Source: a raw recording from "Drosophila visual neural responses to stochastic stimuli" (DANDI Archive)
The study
The authors alter ion channel expression in single cell types of the Drosophila motion-detection circuit and ask how the timing of excitatory and inhibitory inputs sets the speed tuning of motion detection. Direction-selective T4 cells (light edges) receive excitation from Mi1 and Tm3, and inhibition from Mi4 and CT1.

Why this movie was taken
It is one recording of many, collected to measure visual responses of individual cell types under different channel manipulations. This living female fly overexpresses the potassium channel slowpoke in Mi1. Mi1 neurons in the optic lobe are imaged by two-photon microscopy (930 nm excitation) with GCaMP6f, brighter as calcium rises. One grey panel shows fluorescence. The session used visual stimuli, but what was shown during this clip is not stored. Horizontal stripes or uniform flicker are probably stray stimulus light. The clip is a mid-session excerpt (raw frames 6155-6934 of 11576), with 4 raw frames averaged per movie frame: 195 frames about 0.31 s apart, 0 to 59.69 s, assuming 13 Hz (the series header says 3 Hz, taken to be an error). Frames appear already motion-corrected, so black margins and jumps may occur; 1 px smoothing, fixed contrast, 2x enlargement. Bleaching was not corrected. Scale and orientation are unknown. The clip was not chosen for its content and may be uneventful.

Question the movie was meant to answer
Does Mi1 fluorescence change over time during the session, where, and how fast, as distinct from stimulus light and motion?

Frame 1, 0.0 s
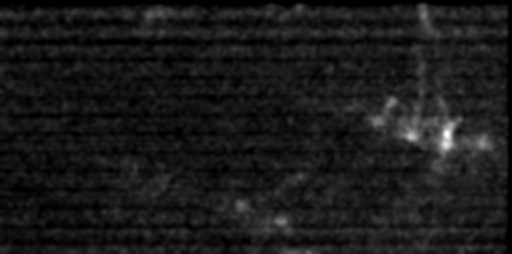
Mi1 neurons carry the light-increment (ON) signal through the medulla. From other work, each column has one Mi1, which is inhibited by glutamate from the photoreceptor target L1. When light rises, L1 releases less glutamate, so Mi1 depolarizes, calcium enters its terminals, and they release acetylcholine onto T4 dendrites in layer M10. Here Mi1 also carries extra slowpoke, a potassium channel opened by depolarization and calcium together. More of it would probably repolarize the cell sooner and shorten or shrink its calcium signals, shifting the timing of excitation to T4; a single clip without a control cannot test that.

At the start, GCaMP6f signal is concentrated in a row of tufted swellings joined to thin, faint neurites, as expected for columnar axons that branch within a medulla layer. Which layer is uncertain, because the orientation is unknown. One swelling is clearly brightest, its neighbours are weaker, and a few dim spots lie apart, perhaps pieces of other Mi1 arbors or cells crossing the focal plane. One frame cannot say whether brightness reflects high calcium, more indicator or better focus. The horizontal bands cross tissue and background alike, so they are probably stray stimulus light, and calcium changes must be judged against them.

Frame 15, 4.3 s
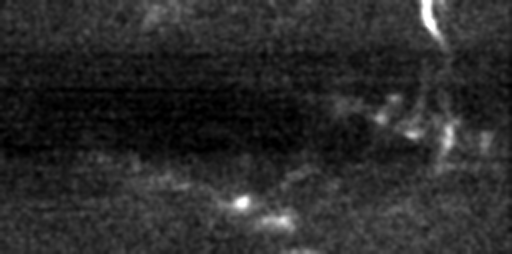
Separate Mi1 arbors raise their calcium at different times, as expected if each column reports light from its own small part of the visual field. One arbor at the tissue edge brightens from about 0.6 s, peaks at 1.5 s and has largely faded by 2.8 s. The axon-like process above the tufts brightens briefly at 2.2 s and strongly from 4.0 s. The two formerly dim spots start up at about 2.8 s and have at least doubled by 3.4 s, then stay near that level to 4.3 s, so their rise takes well under one second. The brightest tuft does not change, which argues against a field-wide focus shift, but the diffuse tuft nearest the spots about doubles with them.

Stray light cannot explain it all: the spots are already brighter at 3.7 s, when the background around them is dark. The fine bands give way to broad, irregular ones at about 3.1 s, so the stimulus probably began to fluctuate, perhaps driving these columns through relief from L1 inhibition. The spots now join a faint line of processes, so they are probably Mi1 arbors in another medulla layer rather than stray fragments.

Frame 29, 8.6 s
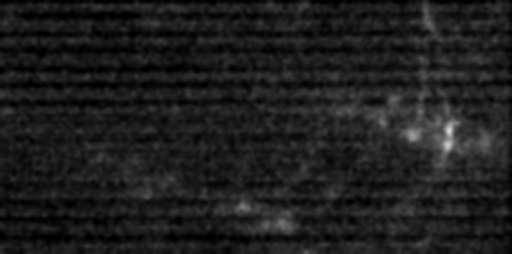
Mi1 calcium falls in the active arbors at different times, so columns appear to respond separately rather than share one network-wide wave. The two paired spots dim by 5.8-6.5 s, recover to a second peak at 7.1 s, then lose most of their signal between 8.0 and 8.6 s. The edge arbor rises again, peaks near 6.5 s and is almost gone by 8.0 s, while the axon-like process declines steadily from about 5.8 s. The brightest tuft and its thin neurites persist, which argues against the whole plane leaving focus, although a slight tilt could add to the dimming.

The fine bands return by 8.0 s, so the stimulus probably changed again. The active arbors may have lost light drive as L1 resumed inhibiting them. Calcium extrusion, and perhaps slowpoke-aided repolarization, would then clear the signal; a drop within about 0.6 s fits GCaMP6f decay but cannot isolate slowpoke's part.

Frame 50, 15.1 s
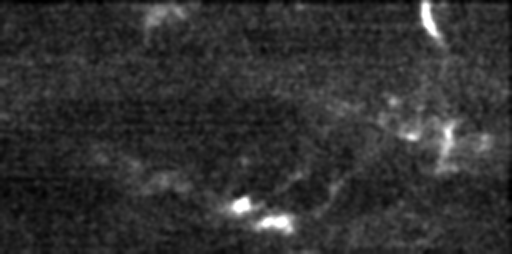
Mi1 calcium rises again in two places, on separate schedules. The axon-like process recovers first: it brightens by 9.8 s, is strong at 10.8 s, and stays high with dips through 15.1 s. The paired arbors remain low until about 12.9 s, climb slowly from 13.2 to 14.2 s, and jump by 14.5 s to well above their neighbours. The brightest tuft barely changes, but the diffuse tuft nearest the pair and a swelling just beneath the brightest tuft also gain by 15.1 s. The process stays bright while the thin neurites below it do not, so it may belong to a different Mi1 whose arbor lies outside the plane.

The paired arbors again rise just after the fine bands give way to broad, irregular ones, as near 3 s, which supports a response to fluctuating light, probably through relief from L1 inhibition. The process rises about three seconds earlier, while the fine bands persist, so nothing visible in the stray light accounts for it: it may see another part of the stimulus, or its activity may be spontaneous. Faint oblique neurites and an arbor at the opposite tissue edge also appear by 15.1 s; a small focal shift may contribute. Extra slowpoke evidently does not abolish large calcium rises.

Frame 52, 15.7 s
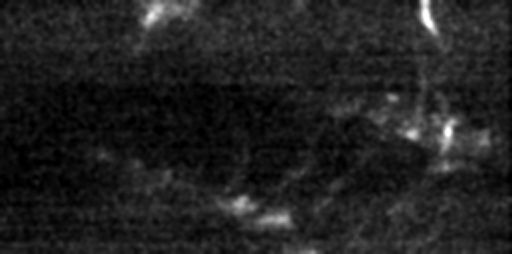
Signal in the paired Mi1 arbors drops quickly, but it is too early to say that their second response is ending. They dim at 15.4 s and again by 15.7 s, falling to about half their peak but still above their surroundings; the first response dipped in the same way and then recovered. The darker background explains part of the first step, but not the second, when the tissue around them gets no darker. Either calcium is being pumped out between two moments of drive, near the speed limit of GCaMP6f decay, or the arbors have partly left the focal plane.

Over the same interval, the arbor at the tissue edge, on the axon-like process's side, brightens to a peak, while that process and the brightest tuft stay high. Opposite changes in separate columns argue against one field-wide cause. However, the paired arbors look smeared and a thin neurite newly appears above the tufts, so a small focal shift probably contributes, making the size of either calcium change uncertain.

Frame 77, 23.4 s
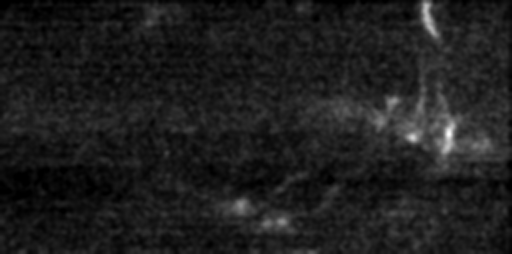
The paired Mi1 arbors regain high calcium and then lose it together. They are brighter at 16.9 s than at 15.7 s, stay bright at 18.2 s, and have dropped to a weak level by 19.4 s. The dip at 15.7 s was therefore an interruption, perhaps partly a focal shift, and the response lasted about five seconds, like the first. The arbors are still bright at 18.2 s, when fine bands have already returned, and take about one more second to fade. Average stray light is about the same during fine and broad bands, so the pair is probably losing drive because the light stops fluctuating, not because it darkens; calcium extrusion then lowers the signal.

The edge arbor fades by 16.9 s while the pair is high, again favouring separate columnar signals. The axon-like process weakens by 18.5 s and recovers by 23.4 s as broad bands return, when the pair has only just begun to rise. Because oblique neurites and the thin neurites above the tufts sharpen with the process, refocusing probably contributes to its recovery. The brightest tuft persists throughout.

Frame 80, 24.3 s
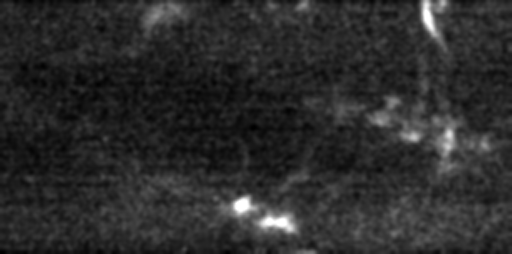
The paired Mi1 arbors take up calcium again, for the third time as broad bands replace fine ones. Both are clearly brighter by 23.7 s, about half a second after the bands change. The more compact arbor is near its maximum by 24.0 s, and both are higher still at 24.3 s, though display clipping hides part of the gain. Repeated rises linked to band changes strengthen the case for visual drive. Because the light now fluctuates around much the same average level, each brief increase probably relieves L1 inhibition anew and adds calcium.

Stray light does not explain the rise, because the arbors brighten between 23.7 and 24.0 s without a matching gain in nearby tissue. The edge arbor on the axon-like process's side also brightens modestly, this time alongside the pair, and so does the swelling beneath the brightest tuft. The thin neurites above the tufts fade and the brightest tuft softens, so a small focal shift probably alters some amplitudes.

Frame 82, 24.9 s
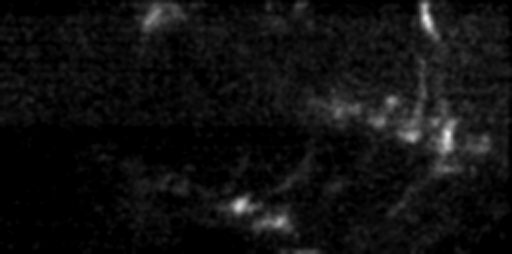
Calcium in the paired Mi1 arbors has probably begun to fall, but less than the dimming suggests. The partner arbor dims first, by 24.6 s, and both are weaker at 24.9 s. Stray light drops sharply in that last step, lowering tissue and background together. The partner seems to lose more than the nearby tissue does, so lost background alone probably does not explain its decline. For the compact arbor, clipping at its earlier maximum hides the true size of the loss.

The brightest tuft and the edge arbor on the axon-like process's side stay visible despite the darker background, so not every column is losing calcium. However, the thin neurite above the tufts and the oblique neurites sharpen as the pair blurs, so the plane has probably shifted slightly; their appearance need not mean calcium entry. If the stimulus darkened, L1 could be re-inhibiting these Mi1 cells, but the similar dip at 15.7 s reversed, so this one may not end the response.

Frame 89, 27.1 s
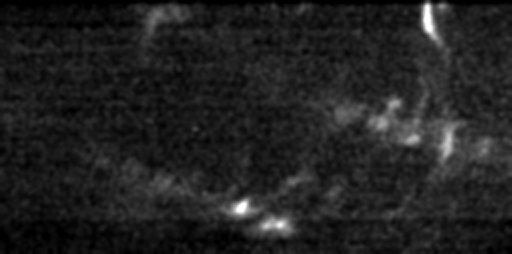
The paired Mi1 arbors hold their calcium high instead of ending their third response, so the dimming at 24.9 s was a brief dip like the one at 15.7 s. Both recover by 25.5 s, dip again to little more than half their peak at 26.2 s, and are bright again from 26.8 through 27.1 s. Sustained drive, or repeated light increases too close together for GCaMP6f to separate, could maintain this level, so extra slowpoke does not force the signal to end within a second.

The edge arbor on the axon-like process's side loses signal from 25.2 s and stays weak through 26.8 s, again on its own schedule, while the process remains bright. Its partial return at 27.1 s coincides with a tissue shift. Two adjoining tufts brighten from 25.8 s, reach about one and a half times their earlier level at 26.5 s and soften by 27.1 s. They do so over a dim background and while the brightest tuft gets slightly weaker, so this may be a real calcium rise in those columns, although changing sharpness in nearby neurites makes a focal contribution plausible.

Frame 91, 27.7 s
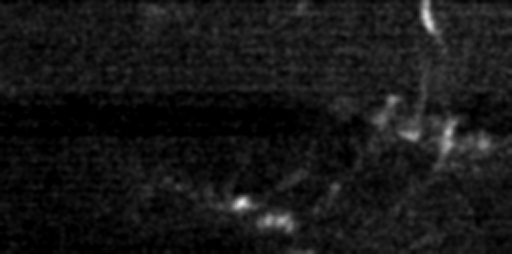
Signal falls again in the paired Mi1 arbors and in the edge arbor on the axon-like process's side, although tissue movement obscures how much of this is calcium. The pair dims by 27.4 s and a little more by 27.7 s, while the tissue nearby gets slightly brighter again; it has lost about a quarter to a third of its 27.1 s level and is still far above its low phase. The edge arbor is almost gone by 27.7 s, also against a brighter background. A pause in the light increases, followed by calcium extrusion, would explain this, but earlier dips of this size reversed within a second, so it need not mark the end of the response.

The tissue has also moved: the structures shift together, and an arbor at the opposite edge edges into view, so its appearance need not mean calcium entry. The thin neurite above the tufts now runs continuously down to one of them, which suggests it is that columnar Mi1's axon coming into the focal plane. A dark band crosses some tufts, so their dimming is not clear evidence of falling calcium.

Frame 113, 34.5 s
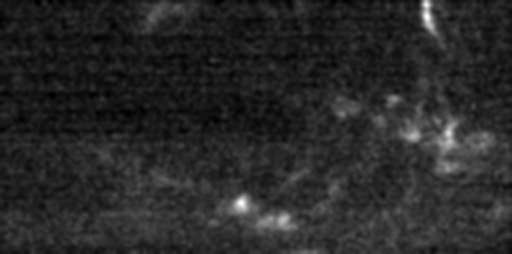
The paired Mi1 arbors now complete a calcium cycle and begin a fourth rise. Their third response rebounds once more at 28.0 s, then loses most of its signal by 28.6 s as fine bands return, and the rest fades to near background by 31.1 s. They stay low through 33.2 s, when broad bands return, then jump by 33.8 s while nearby tissue gets darker, so stray light does not explain it; a short dip at 34.2 s has reversed by 34.5 s. Broad bands began near 3, 13, 23 and now 33 s, so the stimulus probably alternates about five seconds of fluctuating light with five of steady light, and these columns respond to the fluctuations.

The axon-like process follows a similar cycle, low near 31.1 s and climbing from 33.2 s, a little before the pair. The edge arbor on its side brightens slowly from 31.1 s in steady light, peaks near 33.2 s and weakens as the pair climbs, so columns differ in phase. Beneath the brightest tuft a swelling brightens, as it did about two seconds into the previous two broad-band periods, so this is probably a brief response of its own rather than only a focal shift.

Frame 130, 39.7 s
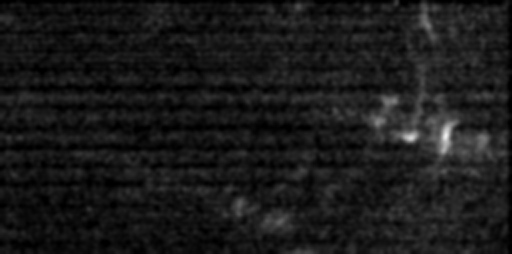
The paired Mi1 arbors sustain their fourth calcium response and then lose it abruptly, completing another roughly 10 s cycle. They dip at 35.4 s, peak at 36.0 s, dip briefly to about half at 36.6 s, stay high from 36.9 to 37.8 s, and lose most of their signal by 38.8 s as fine bands return. Between 37.8 and 38.2 s they drop by about half while the tissue around them gets slightly brighter, so lost stray light cannot explain the fall. The light has probably stopped fluctuating rather than gone dark, which would leave Mi1 without fresh relief from inhibition while calcium is extruded. A plateau of over three seconds again suggests that continued input, not slowpoke alone, sets response duration.

The axon-like process and the edge arbor on its side also fade by 38.8 s, so these columns differ in onset but end together here. The diffuse tuft nearest the pair, which brightened with the pair in each broad-band period, disappears as well. The brightest tuft persists and the axon-like neurite above the tufts stays visible at 39.7 s, arguing against wholesale focus loss, though a slight tilt may contribute.

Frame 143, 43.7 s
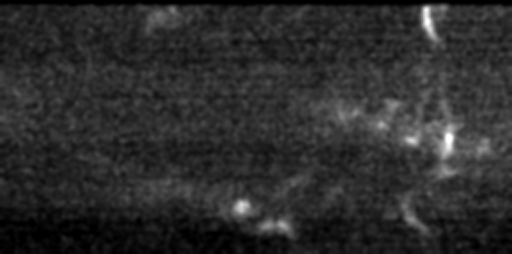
The paired Mi1 arbors begin a fifth calcium rise on schedule, following rises near 3, 14, 24 and 34 s. During the steady-light interval the compact arbor brightens only once, for a single moment at 40.6 s. Both arbors are weak at 43.1 s, then brighten clearly by 43.7 s, although stray light is very low beside and below them. The fine bands have just given way to broad ones, so renewed light fluctuations probably relieved inhibition in these columns again. The prediction of a roughly 10 s stimulus cycle therefore holds; the size of this response cannot be judged yet, because the pair is still at only about half of its earlier peaks.

The axon-like process brightens in the same step instead of leading the pair, so its earlier lead is not fixed. The diffuse tuft nearest the pair and the swelling beneath the brightest tuft also return. Part of this gain may be focal: the tissue shifts, the thin neurite above the tufts fades, and a curved neurite sharpens on the pair's side of the brightest tuft. That curved neurite was already faintly visible at 41.8 s, so its brightening could reflect refocusing, calcium entry or both.

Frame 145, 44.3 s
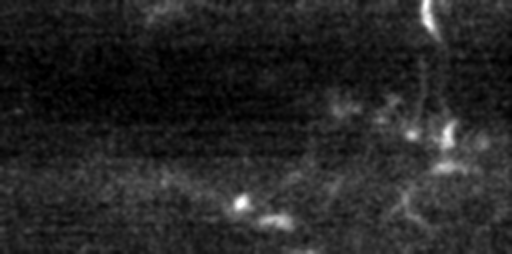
The paired Mi1 arbors continue their fifth calcium rise, most clearly in the compact one. Both pause or dim slightly at 44.0 s, then brighten by 44.3 s, when the compact arbor clearly exceeds its 43.7 s level. The tissue around them also gets brighter in that last step, but by much less, so stray light explains only part of the gain. Continued light increases probably keep calcium entering faster than it is extruded, while the brief pause may reflect movement.

The axon-like process stays bright, and the diffuse tuft nearest the pair remains visible after its background darkens, so its signal comes from GCaMP6f rather than stray light. The swelling beneath the brightest tuft reaches its highest level so far. It also peaked one to three seconds into the broad-band periods near 15, 24.6 and 34.8 s, so it is probably an arbor that answers the start of the fluctuations with a short calcium rise. The curved neurite, which reveals a side branch at 44.0 s, has not shown such repeats, so focus and movement may explain it, as they probably do the opposite-edge arbor that comes into view.

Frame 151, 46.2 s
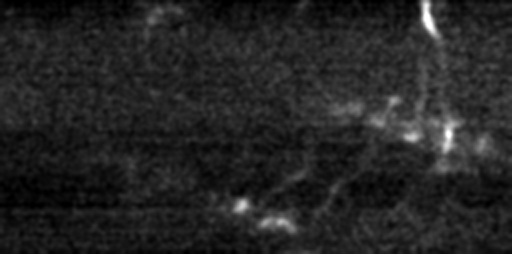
The paired Mi1 arbors hold their fifth calcium response on an uneven plateau, as in earlier cycles, so calcium entry and extrusion are roughly balanced over a second or two while the light keeps fluctuating. Both arbors dip at 45.2 s and recover by 45.5 s, remaining well above tissue that has become darker. The compact arbor is somewhat weaker at 46.2 s, but this loss is no larger than the earlier dips, so it need not mean the response is ending. The axon-like process also stays bright. In other work, one step of light gives Mi1 a peak that sags to a plateau within about two seconds, and that plateau depends more on GABA than on L1's glutamate receptors (PMC6845231), so relief from L1 alone may not hold the signal up.

The swelling beneath the brightest tuft fades over about a second, as it did after its earlier peaks, which fits a short response to the onset of the fluctuations. The curved neurite fades and oblique neurites beside the pair sharpen at the same time, so a focal shift probably adds to it. By 46.2 s one oblique neurite can be followed from beside the pair most of the way toward the tufts. It is probably a columnar axon linking Mi1 arbors in two medulla layers, though its connection to either paired arbor is not resolved.

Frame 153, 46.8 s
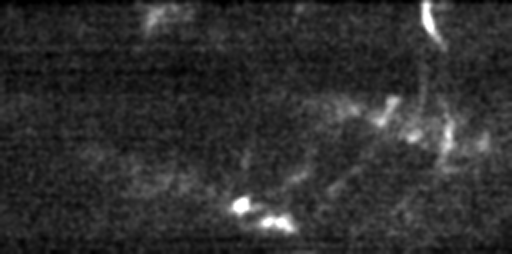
The paired Mi1 arbors gain calcium strongly again within their fifth response, so the weakening at 46.2 s was a dip. Both jump by 46.5 s and are very bright by 46.8 s, with clipping probably hiding part of the gain. Repeated light increases, each relieving inhibition of Mi1, could top up calcium before it clears, which would make the plateau a run of overlapping responses. The tissue around the pair brightens only slightly, so stray light explains little of the rise.

The edge arbor on the axon-like process's side also brightens, and the tufts nearest the pair stand out more although the stray light above them falls, consistent with drive to several columns. Focus probably contributes too: the oblique neurite beside the pair becomes fragmented, while a faint strand between the paired arbors and a diffuse patch beyond the compact one appear. The strand does not prove they belong to one cell.

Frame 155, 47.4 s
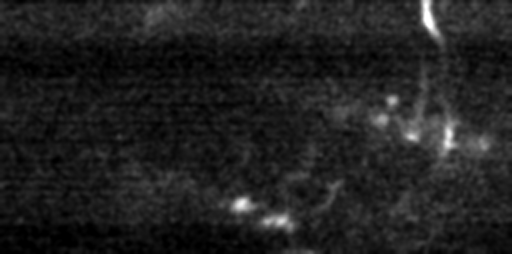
Signal is falling in the paired Mi1 arbors and in the edge arbor on the axon-like process's side. Both paired arbors weaken slightly by 47.1 s, as stray light drops around them, and both are clearly dimmer at 47.4 s although tissue beside them gets little or no darker. The edge arbor fades mostly in that last step without local darkening. Calcium extrusion after a last light increase would explain this. The response is about four seconds old and so near its usual span, but the pair remains well above background and earlier dips reversed.

Focus also changes: a forked neurite sharpens beside the pair, the opposite-edge arbor appears, and one tuft separates into two spots. At 47.1 s two thin neurites descend to the tufts, one apparently continuing from the axon-like process to the brightest tuft. The process may therefore be that tuft's Mi1 axon, weakening my earlier suggestion that its arbor lies outside the plane.

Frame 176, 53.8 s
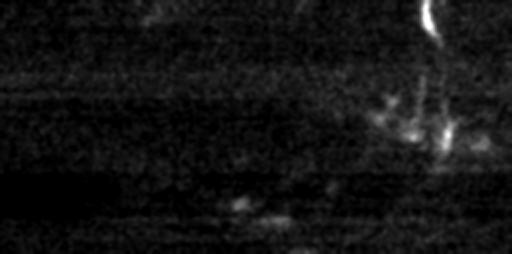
The paired Mi1 arbors finish their fifth calcium response and begin a sixth, roughly 10 s after the last onset. They hold at 47.7 s, then lose most of their signal by 48.6 s as fine bands return, and fade further by 49.5 s. Stray light is on average only slightly lower in the fine-band interval and far steadier, so these cells probably lose drive because the light stops fluctuating, while calcium is extruded. The pair stays low through 52.9 s, then brightens modestly from 53.2 to 53.8 s as broad bands return and the tissue around it darkens, so stray light cannot explain this rise.

The axon-like process also dims by 48.6 s, but recovers ahead of the pair, slightly by 52.3 s and strongly by 53.2-53.5 s. Its low phase is probably real calcium loss, because the thin neurite above the tufts and the brightest tuft stay visible meanwhile. At 53.8 s a faint neurite again seems to link the process to that tuft. If they are one Mi1, the tuft's near-steady signal is puzzling; high resting fluorescence may mask its changes, or they may be separate cells.

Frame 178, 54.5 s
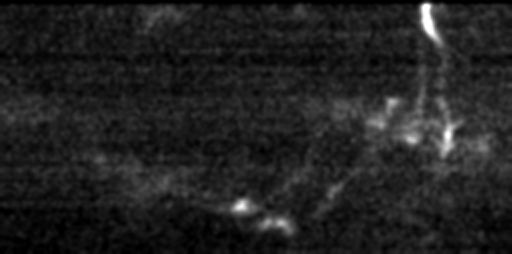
The paired Mi1 arbors climb steeply into their sixth calcium response. They hold nearly level at 54.2 s, when the tissue around them gets brighter, then jump by 54.5 s without a matching gain beside or below them, so stray light explains little of the jump. The slow start followed by a sharp rise resembles the cycle near 14 s. Repeated light increases would let calcium enter faster than it is cleared. The axon-like process was already at its full level by 53.5 s and simply stays there, so in this cycle it leads the pair by about a second. The edge arbor on its side stays near its baseline, with no clear gain or loss.

A diffuse patch returns beyond the compact arbor, as at 46.8 s, when the pair was also very bright. It does not span the field like a stray-light band, so it may be out-of-focus Mi1 arbors of neighbouring columns responding too. However, the tissue shifts and two oblique neurites reappear, so focus probably contributes. A beaded strand now runs from the process almost continuously to the brightest tuft, strengthening the case for one Mi1 axon.

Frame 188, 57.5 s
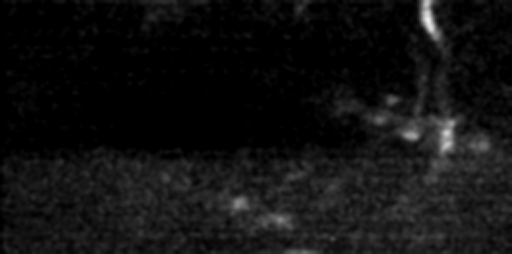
Calcium is probably falling in the paired Mi1 arbors after a sixth response of over three seconds, which has been weaker than the others. They drop back at 54.8 s, are brightest at 55.1 s, dip at 55.4-55.7 s as stray light drops, and recover by 56.0-56.3 s. Even these peaks reach only about four fifths of the earlier maxima, although the brightest tuft is undimmed and the axon-like process is as bright as ever, so bleaching or a field-wide loss of focus is unlikely. The pair stays fairly bright through 56.9 s, then loses about half its signal by 57.5 s although the tissue around it stays lit, so lost stray light cannot explain the fall. A lull in light increases with calcium extrusion would. The pair is still above background and earlier dips reversed.

The edge arbor on the axon-like process's side brightens by 55.1 s, stands out against a dark background at 55.4 s and weakens from 55.7 s, again out of step with the pair. The process and tufts remain visible at 57.5 s where stray light is nearly absent, confirming GCaMP6f signal there. The opposite-edge arbor reappears as the oblique neurites fade, so movement probably exaggerates the pair's loss.

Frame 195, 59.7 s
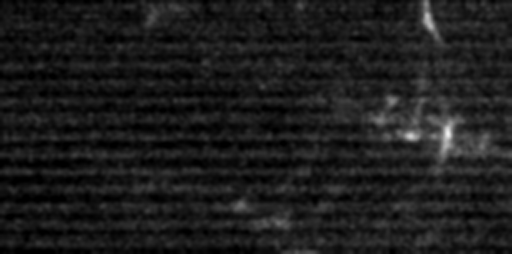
The paired Mi1 arbors now end their sixth calcium response, about four seconds after its steep rise. The dimming at 57.5 s was only a dip: both arbors brighten again by 57.8 s while stray light is low around them. They then lose signal in steps as fine bands return, both falling by about half at 58.2 s and reaching a low level by 58.8-59.1 s. The light has become steady rather than dark, so these cells probably lost the brief light increases that relieve their inhibition, while calcium was extruded. Both arbors blur at 59.1-59.4 s as the opposite-edge arbor appears, and sharpen faintly at 59.7 s, so a focal shift exaggerates the lowest level.

The edge arbor on the axon-like process's side brightens slightly at 58.8-59.4 s, after the pair has fallen, and fades at 59.7 s. The process narrows and weakens by 59.7 s, also later than the pair, while the brightest tuft persists. Six responses about 10 s apart, on a timescale of seconds and differing between arbors, favour visually driven columnar calcium signals. Without the stimulus record or a control fly, slowpoke's effect remains untested.

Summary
Mi1 neurons carry ON signals through medulla columns to T4. From other work, a light increase relieves L1's glutamatergic inhibition, with GABA contributing mainly to the sustained part (PMC6845231); Mi1 depolarizes and calcium enters its terminals.

Here the paired Mi1 arbors went through six calcium responses, with rises near 3, 14, 24, 34, 44 and 54 s. Each stayed high for about four to five seconds with brief dips, then faded by about 8.6, 19.4, 28.6, 38.8, 48.6 and 58.8 s. The sixth was weaker by roughly a quarter. The two arbors moved together, and the diffuse tuft nearest them followed. The axon-like process had a similar cycle, sometimes leading, but also rose once in steady light near 10 s. The brightest tuft stayed nearly steady.

High calcium coincided with broad, changing stray-light bands, which began every 10 s and lasted five; low calcium coincided with fine, regular bands. Average stray light was similar in both, but frame-to-frame variation was about three times larger in the broad phase. The cells therefore probably responded to fluctuating light, and fell silent when it became steady rather than dark. Slowpoke's effect remains untested.

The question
Partly answered. Mi1 fluorescence changes repeatedly, most clearly in the paired arbors, and also in the axon-like process and edge arbor. The cycle is about 10 s, with the steepest rises and falls taking roughly 0.3-1 s. The pair is weak at 0.0 s, just starting to rise at 23.4 s, bright at 34.5 s, very bright at 46.8 s and weak again at 59.7 s.

Stray light does not explain this: the pair brightens at 23.7-24.0 s without a matching background gain, and halves between 37.8 and 38.2 s as its surroundings brighten slightly. Motion does not explain the repeated timing, but focal shifts and display clipping make amplitudes uncertain. Visual drive is likely, since responses follow the band changes, but unproven without the stimulus record.

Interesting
1. The pair's responses have several peaks (15.1-16.9, 24.3-25.5, 44.9-46.8 s) and do not simply sag after onset, as Mi1 does after one light step in other work (PMC6845231). Mi1 may be following successive light increases despite extra slowpoke. Low to moderate confidence: the dips match stray light only within the same 0.3 s frame, with no delayed component, so imperfect separation from stray light could contribute. Test: align calcium with the stimulus record, and compare response filters with control flies.

2. The brightest tuft stays nearly steady while the axon-like process cycles, although they sometimes appear joined. The cycling signal fades along the thin neurite and is undetectable before the tuft. Calcium could be compartmentalized within one Mi1, high resting fluorescence could mask changes, or they could be different cells. Low confidence. Test: label single Mi1 cells with a calcium-insensitive red marker and image both layers.

3. Arbors differ in timing. Within the fluctuating periods the edge arbor follows the stray-light level about 0.3 s later, in all six cycles, whereas the pair shows no such delay. A swelling beneath the brightest tuft peaks briefly near 15, 24.6, 34.8 and 44.3 s, one to three seconds after the fluctuations begin. Columns may sample different parts of the stimulus or filter it differently; the edge arbor's largest peak, at 1.5 s in steady light, is unexplained. Moderate confidence in the timing, low in its cause. Test: map receptive fields, then compare responses to full-field flashes.

